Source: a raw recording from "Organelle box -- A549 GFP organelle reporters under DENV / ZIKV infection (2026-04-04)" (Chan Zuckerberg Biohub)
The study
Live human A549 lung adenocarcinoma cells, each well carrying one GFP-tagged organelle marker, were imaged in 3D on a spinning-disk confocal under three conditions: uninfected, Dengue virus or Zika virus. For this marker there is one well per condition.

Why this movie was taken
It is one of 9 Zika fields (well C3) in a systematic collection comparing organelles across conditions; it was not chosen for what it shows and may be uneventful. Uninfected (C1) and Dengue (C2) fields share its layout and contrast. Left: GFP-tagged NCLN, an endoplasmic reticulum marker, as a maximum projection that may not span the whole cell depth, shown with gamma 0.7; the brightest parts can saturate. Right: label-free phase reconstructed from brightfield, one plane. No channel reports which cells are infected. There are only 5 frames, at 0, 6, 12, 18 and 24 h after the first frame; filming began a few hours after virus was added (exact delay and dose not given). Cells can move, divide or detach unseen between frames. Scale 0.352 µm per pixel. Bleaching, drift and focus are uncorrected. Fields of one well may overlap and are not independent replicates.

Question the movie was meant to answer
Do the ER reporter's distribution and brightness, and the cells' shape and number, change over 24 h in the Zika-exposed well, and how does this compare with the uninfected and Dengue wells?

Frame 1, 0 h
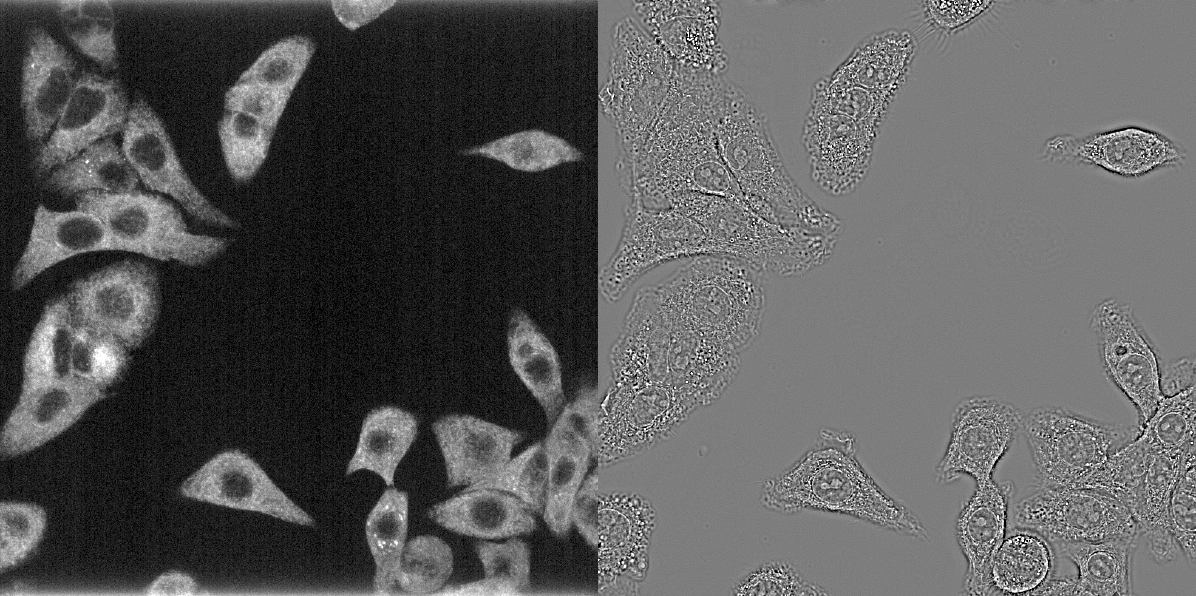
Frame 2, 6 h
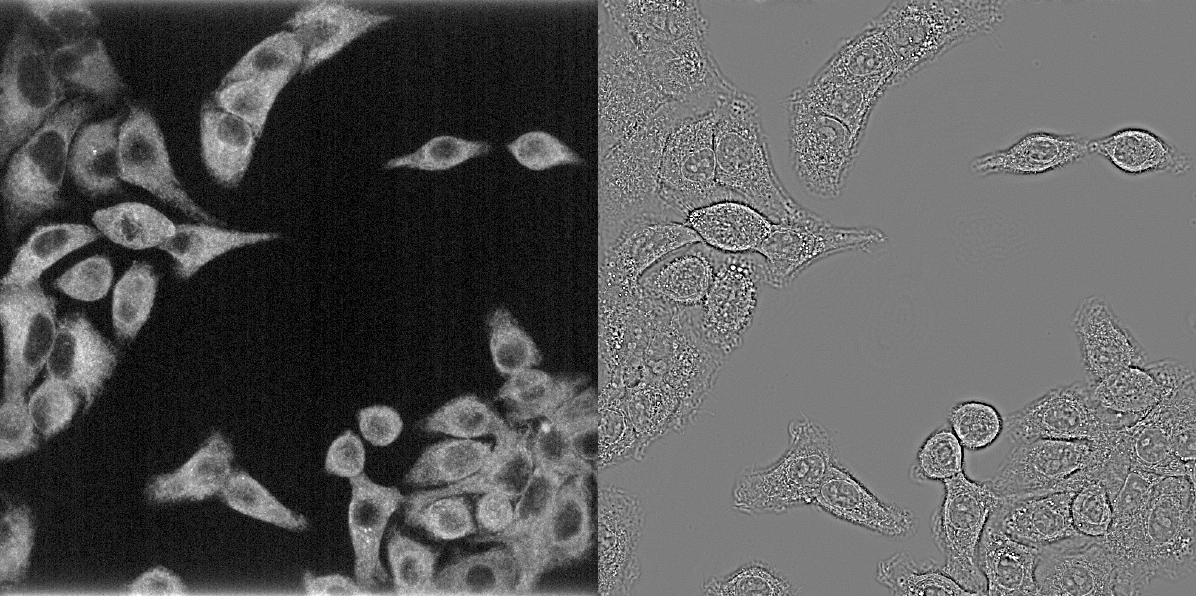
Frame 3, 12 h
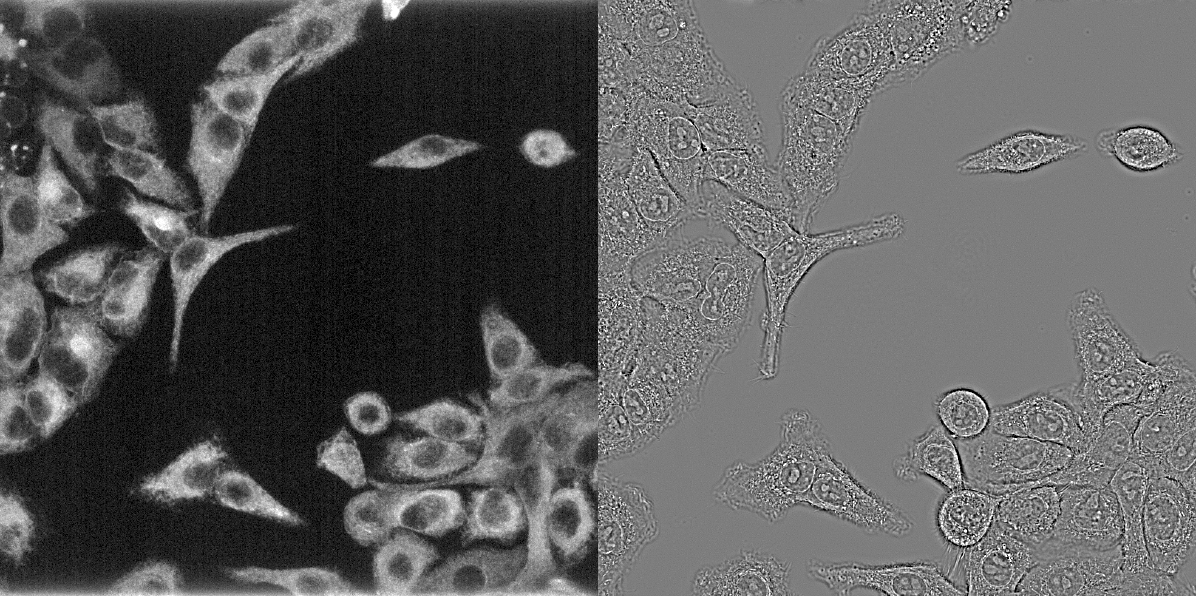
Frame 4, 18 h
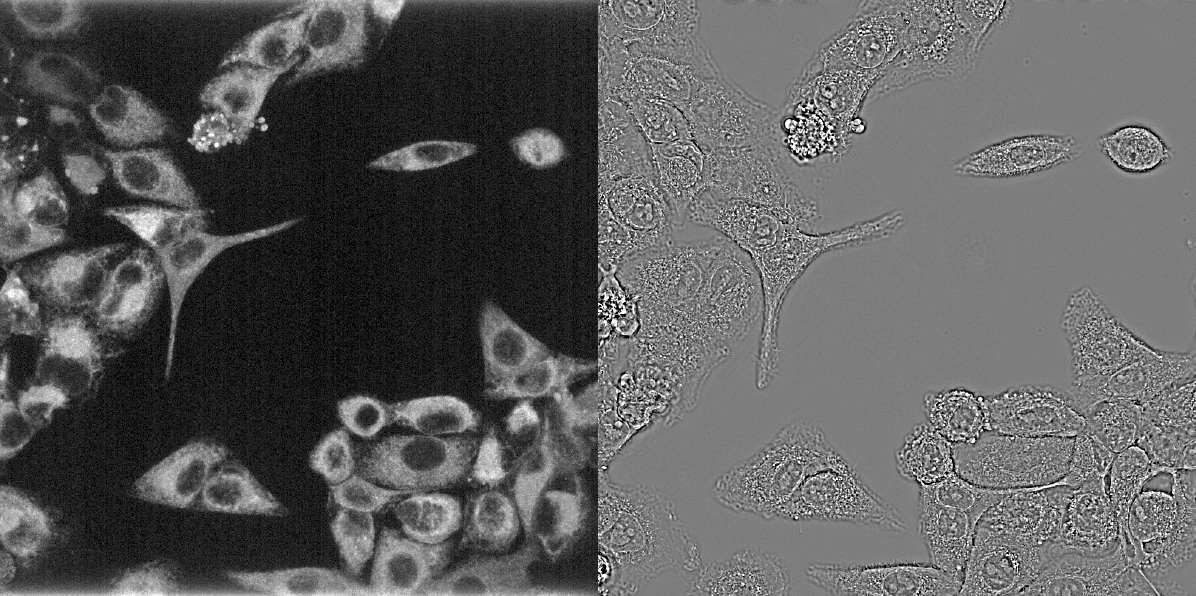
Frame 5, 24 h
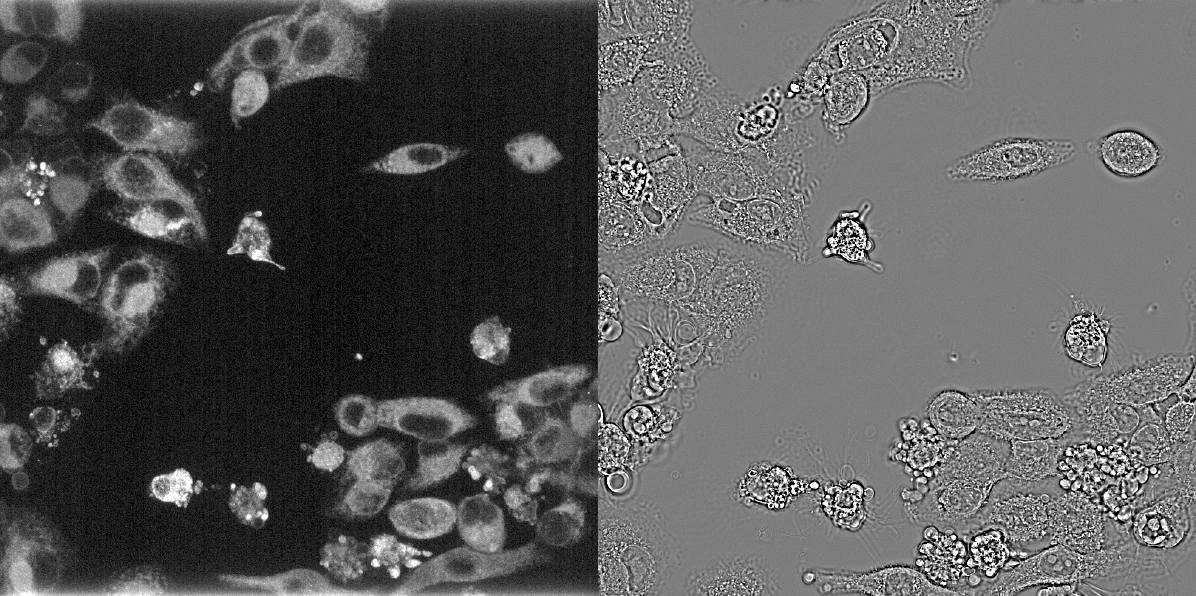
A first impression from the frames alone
Visible ER reorganisation and early death are uncoupled, and cells with diffuse NCLN can collapse first. Seen: at least three cells with masses are alive at 24 h, while both triangular sisters and the long-armed cell, with diffuse NCLN at 18 h, are blebbed bodies at 24 h. Inference: cells that build an ordered replication compartment might hide viral RNA or delay apoptosis, while cells that fail to build one might die early. Equally, the dying cells may be uninfected bystanders killed by secreted factors, or may have built and lost a mass within the unseen 6 h. Infection was not read out, so each explanation remains open.

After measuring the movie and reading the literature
ER clumping does not visibly predict cell death
In one Zika-exposed well, 3 of 5 followed cells whose endoplasmic reticulum had gathered into a clump were alive six hours later and 2 were dead, while 7 of 19 cells without a clump were dead, so clumping and death show no detectable link in this small, coarsely timed sample.

Zika and its relatives draw host endoplasmic reticulum into one-sided, juxtanuclear compartments. The first reader saw cells with such NCLN masses alive at 24 h while three cells with diffuse reticulum had collapsed, and proposed that the two processes are uncoupled. Infection and caspase state, and the order of events within 6 h, cannot be tested here. The test that can be run, fate by mass state, shows no difference.

The individual fates are real. Three left-island mass cells stay adherent at 24 h, and both triangular sisters go from intact to blebbed. The long-armed cell very probably does too, its remnant lying 23 µm away.

The contrast is selective, however. In the same island, mass cell (73,345) goes from adherent at 18 h to a retracted, blebbed body with a bright core at 24 h. A second, (45,402), also dies, though it already looked unwell at 18 h. In all, 2 of 5 followed mass cells and 7 of 19 diffuse cells were dead at 24 h, by eye and with some tentative matches. An automatic proximity test over four fields of this well gave 7 of 30 against 34 of 156; its positive control, earlier phase roughness, did predict death.

Some measurements lean away from independence. None of the six largest bright regions lay near a death (p 0.34), and ZIKV_0 leaned the other way (p 0.08). Power is low, so a moderate protective or harmful effect could be missed. 'Diffuse' is also fragile: one triangular sister had as much bright NCLN at 12 h as surviving mass cells, spread along its arm, and this faded by 18 h. The maximum projection may turn thickness into apparent mass in some cells, though it cannot create the collapse seen in phase.

The uninfected field had neither bright regions nor dead bodies among 57 scored cells, so both accompany the virus wells, with one well per condition. The best reading is that condensation and death advance asynchronously and this sampling cannot order them. Protection, bystander death and transient masses all stay open.

The literature has gone further. In fixed Zika-infected A549 cells, about 80% have one-sided clusters by 24 h; blocking clustering brings forward the CHOP death signal; yet at 72 h nearly all infected cells have clusters and about half have high CHOP (PMC13288479). That covers both the protective hypothesis and the imperfect match. Live Zika-induced ER condensation is also published (PMC10754076). What would be new is a live, infection-resolved comparison of fate with ER state, which this movie does not supply. Interest is low.

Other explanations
1. Clusters protect, and cells failing to form one die early: about 15% as the explanation here. For: HDAC6 knockdown prevents clustering and raises nuclear CHOP by 24 h in Zika-infected A549 (PMC13288479); 0/6 deaths at the largest bright regions. Against: a clear mass cell, (73,345), collapses within 6 h; no difference overall.

2. Dying diffuse cells are uninfected bystanders: 10-15%. For: TRAIL signalling adds to Zika-associated death in neural progenitors (PMC7697661). Against: no direct evidence; in A549 it is loss of RIG-I/interferon signalling that leads to Zika-induced apoptosis (PMC7349056). Not testable here.

3. Diffuse cells made and lost a mass, or dispersed an early enrichment, between frames: about 25%, compatible with the best reading. For: T1's strong enrichment at 12 h fell by 18 h. Against: it was spread along the cell, not compact.

4. Some masses are cell thickness or overlap in a maximum projection: likely for some candidates, unlikely for the main five, which have indented nuclei and were mostly flat in phase. No stack was available to test it.

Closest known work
Nearest: PMC13288479 (opened; J Virol 2026). Same: Zika in A549; ER marker and replication vesicles gather on one side of the nucleus (about 80% of infected cells by 24 h); the authors conclude this delays death pathways, and HDAC6 knockdown gives high CHOP by 24 h; at 72 h nearly all infected cells have clusters yet about half have high CHOP. Differs: fixed cells and knockdown, CHOP rather than observed collapse. Left as new: only a live, same-cell fate comparison, which is inconclusive here.

PMC10754076 (opened). Live ER concentration into perinuclear Zika replication compartments; HeLa; no match for 'death' or 'apopto'.

PMC9640912 (opened). Live single-cell ER and infection reporter; Dengue, U2OS; perinuclear ER intensity rises with infection; no cell-fate comparison in the passages read.

PMC7349056 (opened). Zika-induced apoptosis with shrinkage and blebbing in A549 lacking RIG-I; ER state not addressed in the passages read.

PMC7697661 (opened). TRAIL in Zika-infected neural progenitors; ER state not addressed in the passages read.

PMC8699624 (not opened; abstract). Zika viroplasm organised by microtubules.

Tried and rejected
Blob detection at twice the live median also fired in uninfected cells and at frame edges; used only to propose candidates. The crops in a check include bright cells without compact masses, one cell shown twice and at least two uncertain outcomes, so I do not quote a survival rate from them. The pooled table 2/19 vs 22/192 in a check used a guessed denominator and is withdrawn; a check replaces it. A loose phase-roughness threshold marked normal texture; the stricter one follows visible bodies at 24 h but merges or splits clusters and catches some mitotic or rounded cells. Nucleus counts were unstable (41-72 in one field). P95/median did not separate classes.

